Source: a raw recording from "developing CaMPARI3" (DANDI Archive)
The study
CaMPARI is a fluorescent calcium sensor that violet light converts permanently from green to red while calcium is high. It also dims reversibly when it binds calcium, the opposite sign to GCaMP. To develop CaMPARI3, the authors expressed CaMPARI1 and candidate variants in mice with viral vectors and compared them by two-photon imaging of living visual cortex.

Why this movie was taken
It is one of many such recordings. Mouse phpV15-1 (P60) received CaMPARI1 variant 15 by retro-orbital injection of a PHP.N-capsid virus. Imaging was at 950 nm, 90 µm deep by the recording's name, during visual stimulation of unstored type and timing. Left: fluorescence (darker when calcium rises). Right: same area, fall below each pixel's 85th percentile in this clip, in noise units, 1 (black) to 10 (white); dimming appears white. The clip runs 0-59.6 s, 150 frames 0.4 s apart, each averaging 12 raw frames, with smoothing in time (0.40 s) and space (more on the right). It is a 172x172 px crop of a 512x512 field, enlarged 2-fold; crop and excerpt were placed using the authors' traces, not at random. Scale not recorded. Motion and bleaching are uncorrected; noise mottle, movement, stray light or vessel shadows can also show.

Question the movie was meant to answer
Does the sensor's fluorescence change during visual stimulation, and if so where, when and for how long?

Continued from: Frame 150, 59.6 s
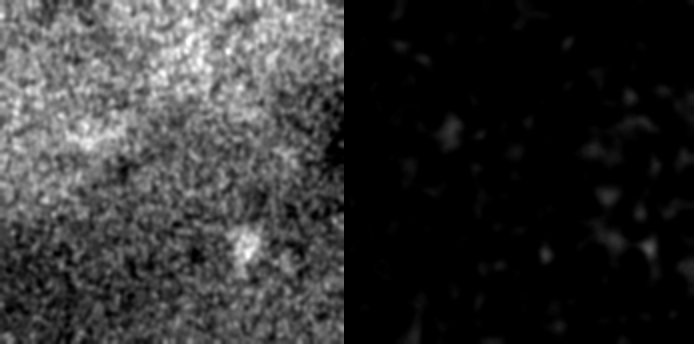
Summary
Cortical neurons carry CaMPARI, whose green form dims when calcium binds its calmodulin and brightens again as pumps and exchangers clear calcium. One isolated bright cell, probably a neuron's cell body, dimmed deeply four times, probably from spike bursts. The first dimming began near 6.0 s, was strong from about 6.8 to 8.0 s and was almost cleared by 9.6 s. The second built weakly from 13.2 s, was strongest at 14.8 to 15.2 s and was nearly over by 16.8 s. The third began near 31.6 s, was strongest at 35.2 s and left only a trace at 36.4 s. The fourth built from 47.2 s, peaked near 48.4 s, about as deep as the third, and was almost gone by 50.0 s. Weaker dimming at 42.0 to 44.4 s and around 56.8 s may reflect a few spikes or movement. The surrounding neuropil dimmed shallowly and repeatedly, as at 12.8, 46.8 and 55.2 s. A second putative cell body dimmed during the same four episodes, least in the first, and changed shape with a probable vessel shadow, so its signal is ambiguous and weakens the case that the later episodes belong to one cell.

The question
The movie answers this partly. The sensor's fluorescence does change: one cell dims strongly and reversibly, best shown at 6.8 to 8.0 and 14.8 to 15.2 s, with later dimming at 35.2 and 48.4 s. The first, second and fourth episodes last roughly 3 to 4 s, and the slowly building third about 5 s. The cell loses about 8 to 9% of its displayed fluorescence (background not removed), near the median visual response of about 10% reported for CaMPARI1 in mouse visual cortex (PMC9871923). Because the tissue clears while this cell stays dim at 8.0 and 15.2 s, field-wide light loss cannot explain it; sideways movement is also small, under a tenth of the cell's width. Changes in focus cannot be excluded, least so in the third and fourth episodes, when both bright cells dim. The neuropil dips grow with local brightness, which calcium in evenly labelled tissue or lost light would both produce; blood-volume changes alone can dim calcium-insensitive GFP in mouse visual cortex during gratings (PMC12119086). Whether vision drove any of this cannot be answered, because stimulus times are missing and the intervals (about 8, 20 and 13 s) are irregular.

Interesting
1. The isolated cell's contrast with its surroundings follows the tissue's dips by about 1 s throughout the clip (correlation about 0.7, versus below 0.3 when the traces are shifted randomly), although the depth of its response varies and some dips, such as 22.4 s, leave no dimming patch. Network input may reach the neuropil before this neuron spikes, its cell body may clear calcium more slowly, or blood flow or focus may drift with the same delay. Confidence is moderate for the lag and low for its cause. Motion-corrected recordings with a calcium-insensitive reference fluorophore and known stimulus times would separate these.

2. The two bright cells vary together (correlation about 0.5), but not fully: the isolated cell dims much more near 7 s, and the other dims alone near 25 s. Shared input with different preferences could do this, as could shared focus changes. Confidence is moderate for the pattern and low for its cause. Repeated stimuli with known timing, plus imaging of several planes, would help.

3. A faint arc (8.0 s) and later a ring (16.0 s) of dimming appeared beside the cell late in its first two responses, above the noise. A neighbouring process with slower calcium is possible; sideways displacement is too small to be an easy explanation, but a focus change is not excluded. Confidence is low. Faster volumetric imaging with a structural label would separate them.

